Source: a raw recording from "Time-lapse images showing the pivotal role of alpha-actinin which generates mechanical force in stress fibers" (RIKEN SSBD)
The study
The authors reduce the actin crosslinker alpha-actinin in mouse C2C12 myoblasts with an shRNA against all four isoforms (a knockdown, not a knockout) and compare them with cells expressing a non-targeting shRNA. The collection holds confocal time-lapses of stress fibers, FRAP of GFP-actin, and 4-hour phase-contrast movies of sparse cells on coated glass or soft gel.

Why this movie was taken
It is one of several single-cell migration recordings, made so that knockdown and control cells can be compared on stiff and soft surfaces. This one shows live knockdown cells, seeded sparsely on a 2.3 kPa fibronectin-coated polyacrylamide gel and grown overnight. Grey is phase contrast; there is no fluorescence. Single panel, 25 frames, 10 min apart, 0 to 240 min; field 353 x 265 µm, 0.441 µm per pixel; 37 C, 5% CO2. No stimulus or drug is recorded. One focal plane of seven (2 µm apart) is shown throughout, with fixed contrast and no drift or background correction; bright halos can clip. Stationary blurred rings are probably out-of-focus material or optics, and a whole-field brightness change is probably instrumental (both inferred). No control is in this file.

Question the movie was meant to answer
How do alpha-actinin knockdown cells move and change shape on a soft gel over 4 hours, if at all?

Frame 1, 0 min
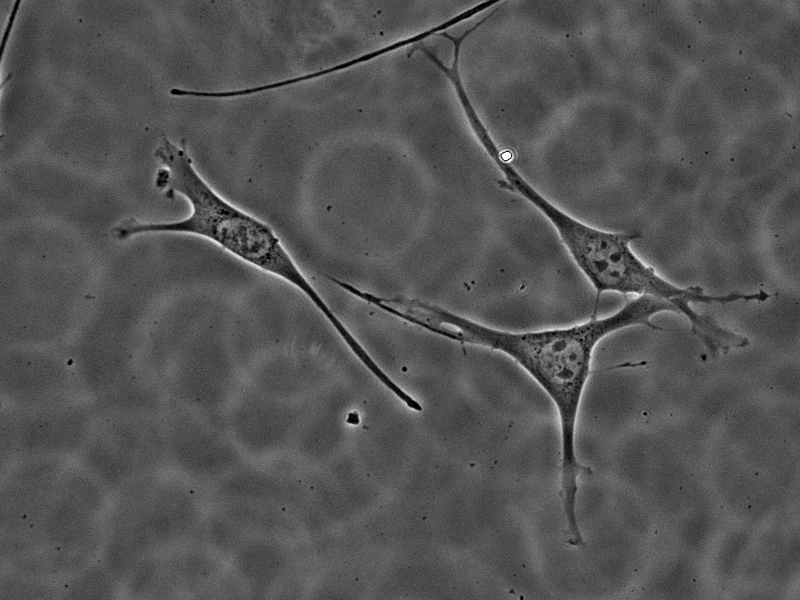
These C2C12 myoblasts, depleted of alpha-actinin, are anchored and spread, but mostly as narrow bodies drawn out into long processes. Normally a myoblast crawls by pushing out actin-rich protrusions, gripping fibronectin through integrins, pulling with myosin II and releasing its rear. Alpha-actinin crosslinks actin filaments in stress fibers and helps couple them to adhesions, so losing much of it could change how force is built, held and released. The gel adds a second constraint: at 2.3 kPa it yields under traction, which in other adherent cells usually limits spreading and adhesion growth. The movie tests whether these cells can still move and remodel their shape.

Three cell bodies are in view, and all look viable. The upper and lower nuclei are pale with discrete dark nucleoli, as expected before mitosis; the left nucleus instead holds irregular dark clumps, so that cell could already be preparing to divide. The left cell has two short arms at one end and a smooth, tapering process of roughly 90 µm at the other, probably a trailing tail, though one frame cannot give direction. The lower cell is stretched between three arms, and its upper neighbour ends in small, frayed or fan-like tips. These two overlap and share a fine strand, so contact may influence their movement. Stress fibers cannot be resolved here, and without a control the elongation cannot be assigned to the knockdown.

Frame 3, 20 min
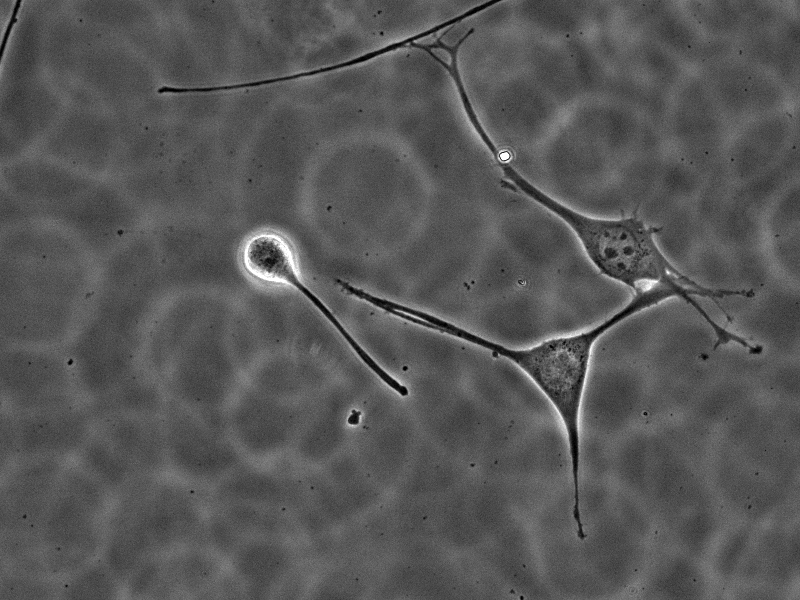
The left cell has let go of its two-armed end and rounded up, while its long opposite process still holds. The arms thinned and shortened first, one leaving a speck at its former tip; within the next 10 min they were gone and the body was tall and phase-bright. Its body shifted about 13 µm toward the process, whose tip pulled in by about 10 µm, so this is mostly adhesion loss with cortical contraction, not crawling. Entry into mitosis is a likely cause: the nucleus was already patchy at 0 min, and by 10 min it was finely granular without discrete nucleoli, as in prophase.

The lower cell also withdraws, losing its thin sheet and side spike as its arms narrow to cords, and its nucleoli dissolve into an evenly grainy nucleus, so it may be entering mitosis as well. Contractility outpacing weak adhesion, or a disturbance at the start of imaging, could also withdraw its edges. The upper cell keeps clear nucleoli but replaces its fan with thin branches.

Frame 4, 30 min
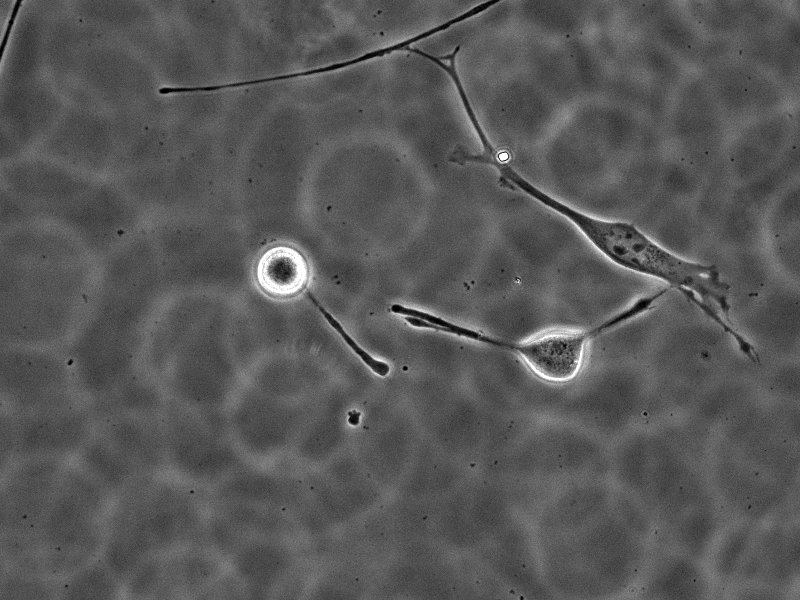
The lower cell is now rounding as the left one did, and mitotic entry has become the likelier reading for both, though the chromosomes cannot be seen. The lower cell's nucleoli faded before its body turned tall and phase-bright. It has lost its roughly 60 µm downward arm entirely, and its opposite-side arm has pulled in by about 30 µm. In other cells, mitotic entry disassembles adhesions while cortical myosin and pressure round the body. A contractile collapse without division is still possible.

The left cell is almost a sphere, and its remaining process has shortened by about 15 µm at the tip. In both cells the arms thin at the body but stay thick or swollen farther out, so cytoplasm is probably trapped there as the neck narrows.

The upper cell stays flat with clear nucleoli, narrows, and pushes out a new frayed side fan while rebuilding its opposite end. Its continued protrusion weakens the idea of a general disturbance and shows that alpha-actinin depletion has not abolished protrusion.

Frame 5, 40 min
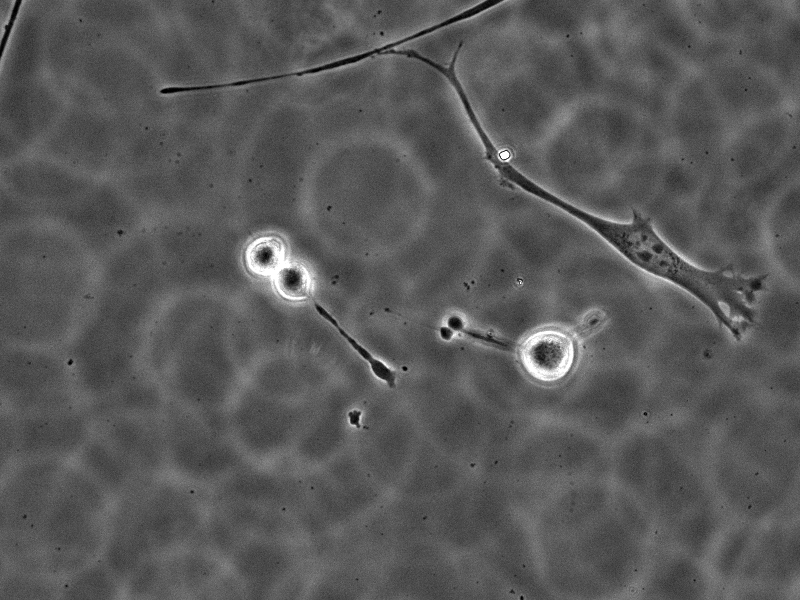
The left cell has divided, so its rounding was mitotic. Within 10 min the single sphere has become two similar round daughters pressed together, which means anaphase and furrow ingression fell between frames. Alpha-actinin joins the contractile ring in other cells, where it is thought to act as a brake and its depletion speeds division (PMC11467475), so successful furrowing under knockdown is not surprising; abscission cannot be judged. The daughters lie roughly in line with the retained process, and one still holds it. That anchor may have helped orient the spindle, as retraction fibers do in other cells (PMC4910015).

The lower cell is now spherical and probably in mitosis too. Its paired arm pulled in by almost 30 µm, its two tips gathering into beads and leaving a faint strand, while the other arm detached from the neighbour and lifted out of focus.

The upper cell migrates: its nucleus advanced about 13 µm toward a newly broadened, ragged front. The side fan noted at 30 min has withdrawn, while the long rear process stays attached.

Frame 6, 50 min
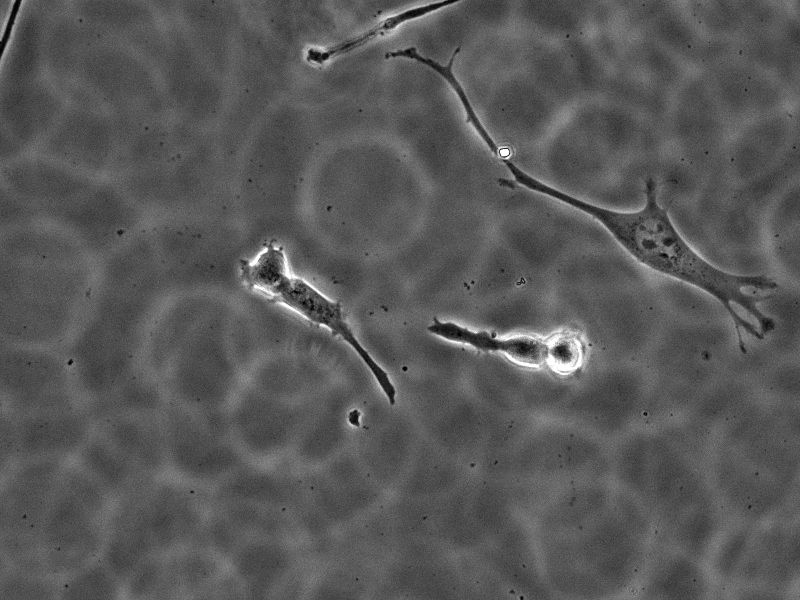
The lower cell has also divided, so its rounding was mitotic too, and both pairs are now in mitotic exit. In each pair, the daughter holding the retained process spreads first: the lower one is already elongated along its old arm while its sister remains round and phase-bright, and the left one lies flatter than its taller, spiky sister. The arms have thickened, and their beads and swellings have smoothed out, so cytoplasm is probably flowing back into them as cortical tension falls and adhesions rebuild. Alpha-actinin depletion has therefore not prevented rapid respreading on this gel. Both division axes follow the retained arm, which supports but does not prove orientation by that anchor.

A long process from a cell outside the field has pulled back about 70 µm, leaving a thick, knobbed tip, and has lost its contact with the upper cell's tail. Stored tension probably helped it recoil after its tip detached. The upper cell's nucleus barely advances as its front splits into prongs and a side spike lengthens.

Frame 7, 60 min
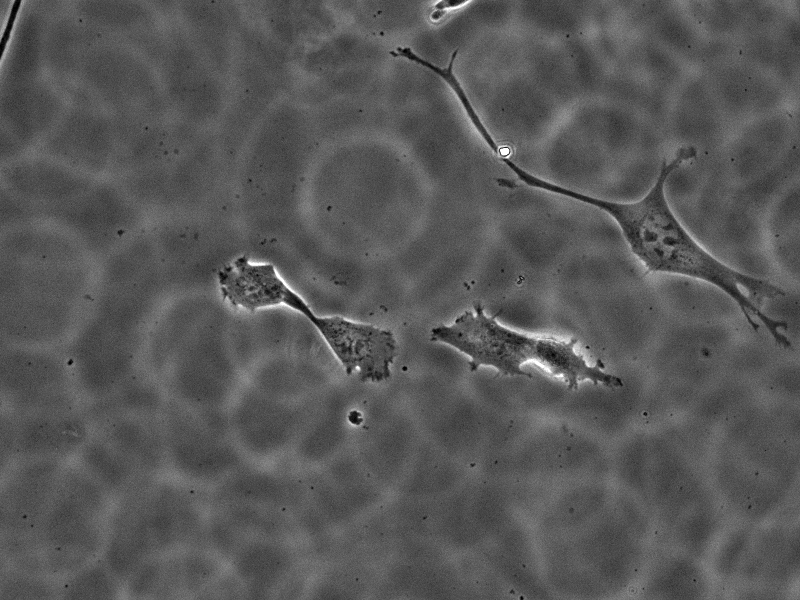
Both pairs of daughters are now rebuilding adhesion, and the left pair is also crawling apart. The distance between its two body centers grew from about 21 to 53 µm in 10 min, leaving a tapered cord about 20 µm long that is probably the stretched intercellular bridge; abscission still cannot be judged. The daughter on the old process has turned that narrow arm into a broad, ragged front, and its sister has flattened and spread the opposite way. Opposed traction probably draws out the cord, so these depleted cells can still protrude, grip and pull on this soft gel.

The lower daughters remain together. The formerly round one has flattened and sent out a spiky new arm, though its halo shows it is still the thicker of the two.

The outside cell's process withdrew another 55 µm or so; such sustained shortening suggests active contraction in addition to recoil. The upper cell's side spike has grown and ends in a small fan, but its nucleus stays put, probably because its opposing arms pull against each other.

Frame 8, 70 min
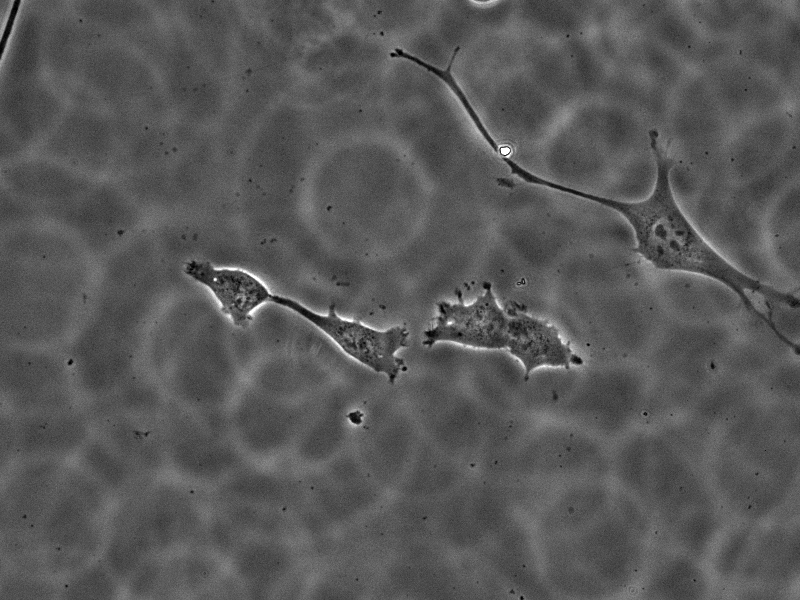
The daughters keep spreading, but they now trade protrusions. In the left pair the bodies drift only slightly farther apart, so the fast separation has slowed. The outer daughter has drawn its broad end into a pointed front about 17 µm farther out, while the cord has lengthened to roughly 30 µm and is thinnest beside it. Its sister's wide front has split into two lobes with a smooth concave edge between them, probably a contractile edge strung between adhesions.

The lower pair is still joined side by side. The later-spreading daughter has lost its halo and flattened, yet its new arm pulled back about 20 µm. Both bodies moved roughly 10 µm toward the other family, while the sister put out new spikes. That early arm probably gripped too weakly to resist the pull.

The upper cell's side spike has lost its fan and its nucleus has advanced about 6 µm toward the lengthening front prongs, which fits my guess that opposing arms had held it back.

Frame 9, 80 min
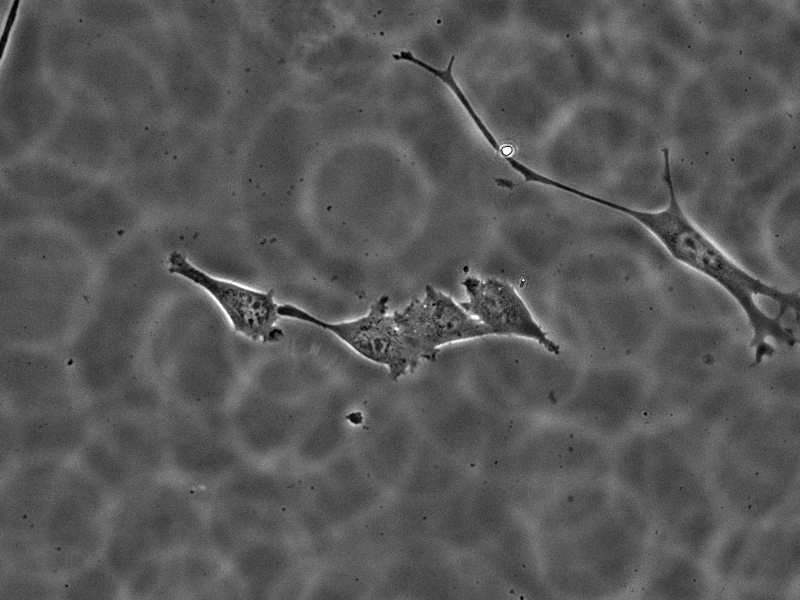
The two families have met and now form a chain of three cells. The inner left daughter and its nearest lower neighbor both advanced about 10 µm, closing the gap between their ragged fronts. Phase contrast cannot resolve their border, so they may be abutting or overlapping; fusion is unlikely without differentiation. The farthest lower daughter travelled about 25 µm. A cleft now partly separates it from its sister, though both still share a smooth, probably tensed lower edge.

The left sisters' cord ends in a thick, blunt knob against the outer daughter, where it was thinnest at 70 min. Cytoplasm has probably gathered there beside a neck too thin to resolve, although one frame cannot tell a thin neck from a break. Dark nucleolus-like spots in the outer daughter fit early G1.

The upper cell's nucleus advances about 14 µm as its side spike narrows and pulls in by about 10 µm and a second front prong widens into a fan. This strengthens the opposing-arms idea, although its long rear process still holds.

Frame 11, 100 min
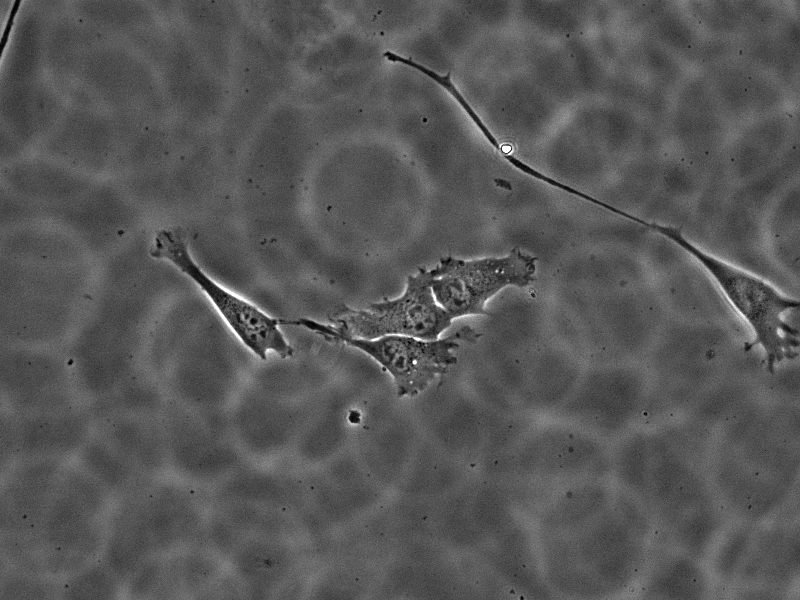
The two families slide past one another, and sharp borders now separate them, so the unresolved contact at 80 min was not fusion. The inner left daughter's nucleus advances about 12 µm behind a widening, toothed front, while its lower neighbor's shifts about 10 µm the other way, behind a ragged sheet spreading beside the cord. Contact has neither stopped these cells nor bound them firmly. The farthest daughter moves back beside its sister, then loses its pointed arm as a broad front spreads from another side, probably shifting adhesion and pull to that edge.

The left sisters' cord was continuous at 90 min and is now drawn to a thin thread, so they are still linked and abscission remains unproven. The outer daughter's tip has widened into a fan.

The upper cell's nucleus jumped about 19 µm as its side spike let go, briefly leaving only a thread, then slowed to roughly 13 µm. Losing that opposing anchor probably helped, though the simultaneously widening front must have contributed; the long rear process still holds.

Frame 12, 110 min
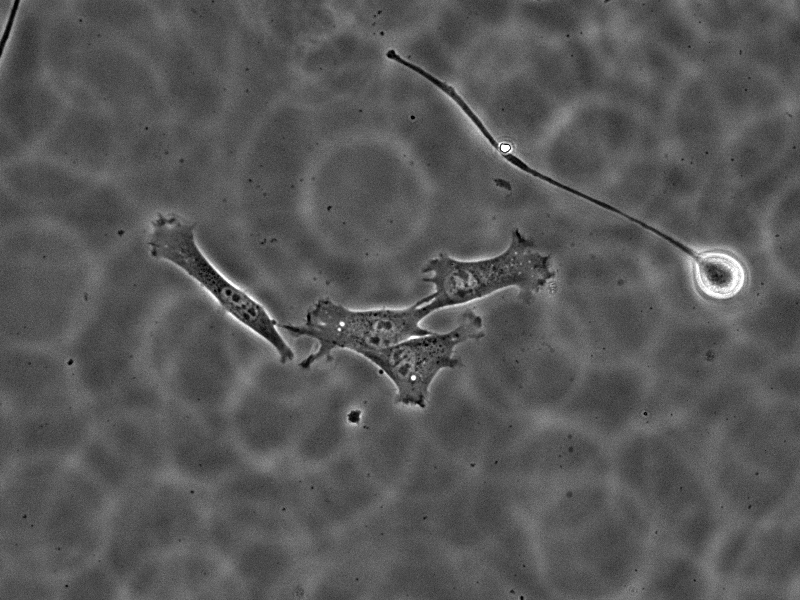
The upper cell has abruptly stopped migrating and rounded up. Its prongs and broad front are gone and its body is a tall, phase-bright sphere, pulled back roughly 20 µm toward the long rear process that still holds. Mitotic entry is the likeliest cause, since its nucleoli were already hard to see at 100 min and both earlier divisions began this way. Chromosomes are not resolved, so a contractile collapse remains possible. The process stays about 165 µm long with its tip almost fixed; it is narrowed beside the body and thicker farther out, probably by trapped cytoplasm.

The lower sisters now pull apart, more than doubling the distance between their nuclei from about 17 to 38 µm, though thin strands still join them. One spreads a toothed front away while the other moves about 17 µm the opposite way, onto the cord, so opposed traction probably separates them.

The outer left daughter's nucleus advances about 13 µm toward its fan as its rear narrows, but its cord's far end is now hidden.

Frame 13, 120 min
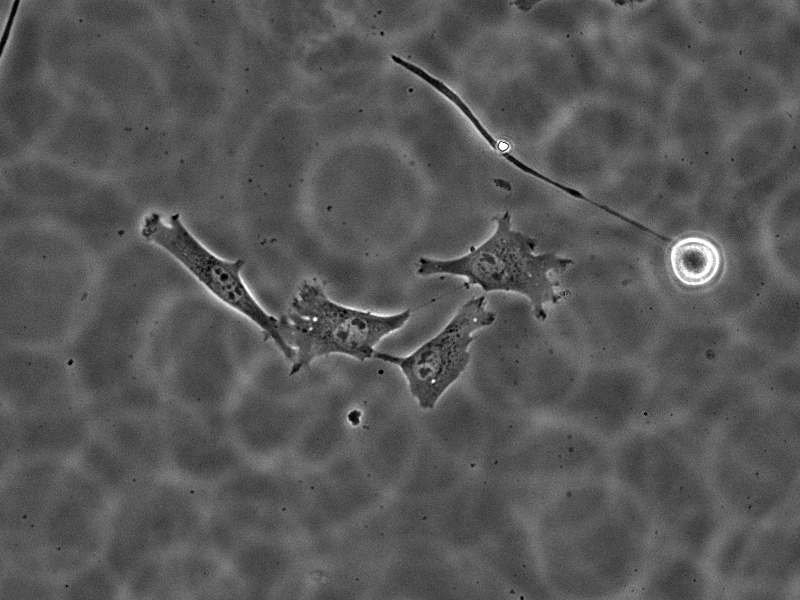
The upper cell stays round and is probably still in mitosis. Its sphere has become more regular and moved about 13 µm along its process, whose tip barely moves, so the retained adhesion still acts as an anchor while the cell shortens this tether. Roughly 50 µm of process beside the body has thinned, ending abruptly at a swelling; cytoplasm has probably drained into the body or been squeezed outward. No furrow is visible, so contractile collapse is not excluded.

The lower sisters keep separating: their nuclei are now about 68 µm apart, linked by a faint, beaded thread, perhaps a bridge remnant or retraction fiber. One spreads several prongs outward while the other advances beneath or over the outer left daughter's rear. The inner left daughter, having slid past that cell, moves about 9 µm away, drawing out a short, dark tail. Contact therefore still does not hold these depleted cells together. Overlap hides whether the left sisters' cord persists.

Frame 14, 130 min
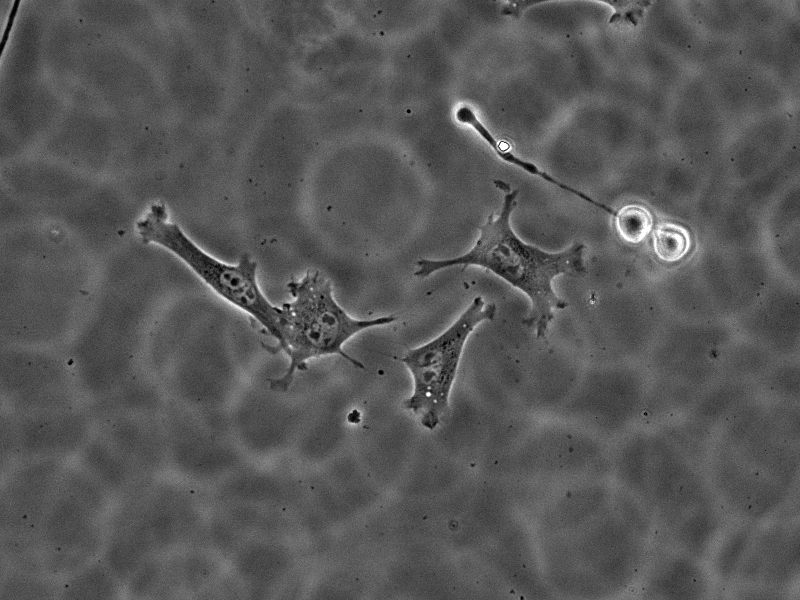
The upper cell has divided, so its collapse at 110 min was mitotic rounding. Its single sphere is now two similar round daughters in line with the process, the third division oriented along a retained arm, which strengthens the anchor idea. Unlike before, the anchor is giving way: the tip has pulled in by about 40 µm and swollen into a knob, and the pair sits roughly 20 µm closer, so the tether has nearly halved. Probably its adhesions let go while the process stayed contractile, packing cytoplasm into the retracting end.

The earlier daughters disconnect. The beaded thread between the lower sisters is no longer visible, and the inner left daughter has lost its dark tail, with open gel beside it. Both sister pairs are therefore probably separate, although finer strands could escape detection. One lower sister spreads into four arms with smooth concave edges between them, probably tensed between adhesions; the other moves about 14 µm further onto the outer left daughter. These depleted cells still generate tension after division.

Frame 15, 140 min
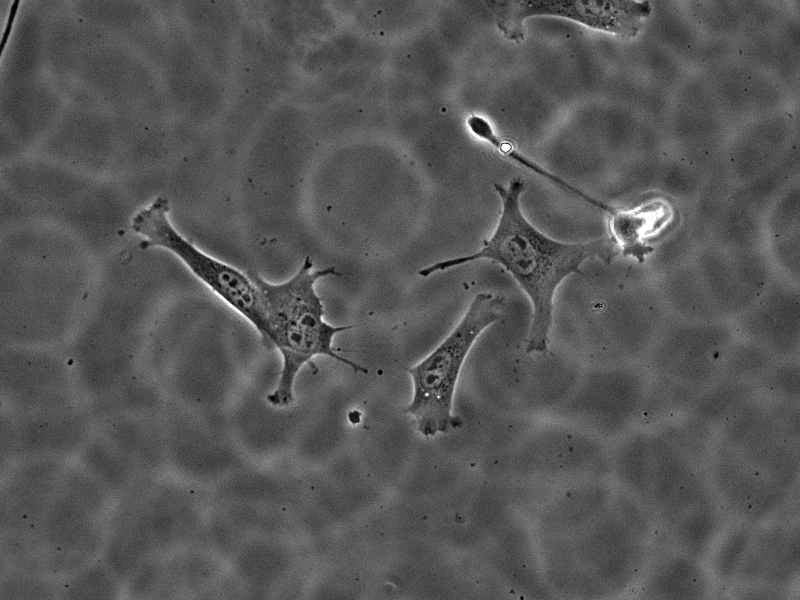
The newest daughters have begun respreading, so mitotic exit is under way in the third division too. A short, ragged foot now grips the gel beneath the pair, and the daughter on the process shows a darker, flatter body. Her sister stays phase-bright, loses her spherical outline and swings about 14 µm around her, so the pair has left the division axis, probably because the rounded sister is weakly attached.

Unlike the earlier retained arms, this process is not refilling and spreading. Its tip retracts only about 9 µm, against 40 µm before, while swellings along the shaft smooth out and the end knob enlarges, so cytoplasm has probably pooled there.

The four-armed cell extends a thin arm about 14 µm to the newborn pair, while its nucleus shifts about 6 µm that way and its opposite arm narrows to a cord. That looks like polarization, though its other arms still hold. The overlapping lower sister moves another 7 µm onto the outer left daughter. Another cell advances into the field from above.

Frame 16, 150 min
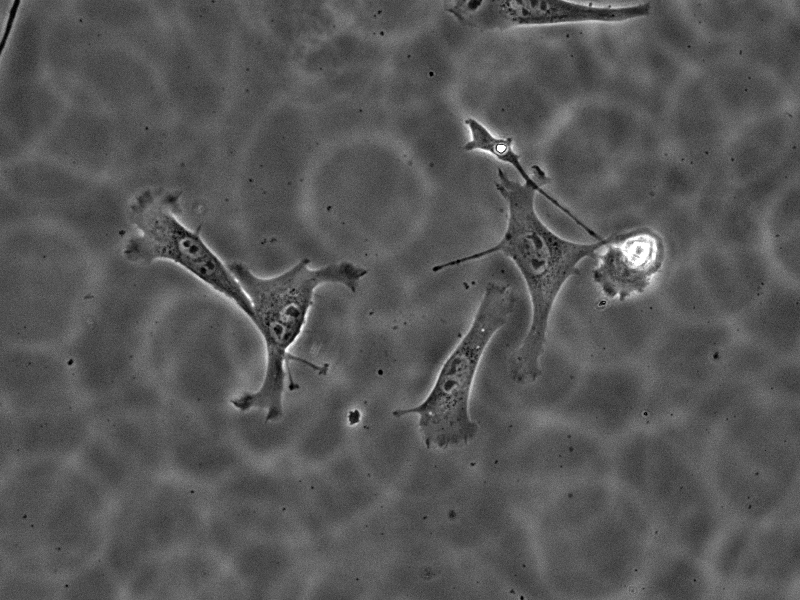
The newest daughters are rebuilding adhesion at both ends of their process. Its blunt knob has opened into a small two-pronged foot with almost no further retraction, so the pooled cytoplasm and membrane have probably supplied local protrusion that caught the gel again. Beside the bodies, the short foot has widened into a flat, toothed skirt, while one sister stays phase-bright and rounded, so spreading is again unequal.

The four-armed cell's nucleus moves another 7 µm toward the pair. Its opposite arm thins and pulls in by about 6 µm, supporting polarization, but another arm extends about 14 µm with a small fan, so direction is still contested. One arm now meets or crosses the process.

The outer left daughter's nucleus advances about 23 µm behind a broadening front, and its overlapped neighbor gathers its spikes into fewer arms. Their nuclei separate from about 36 to 51 µm and a sharp border now runs between them, so their overlap is shrinking, although the two cells still touch along the outer daughter's rear.

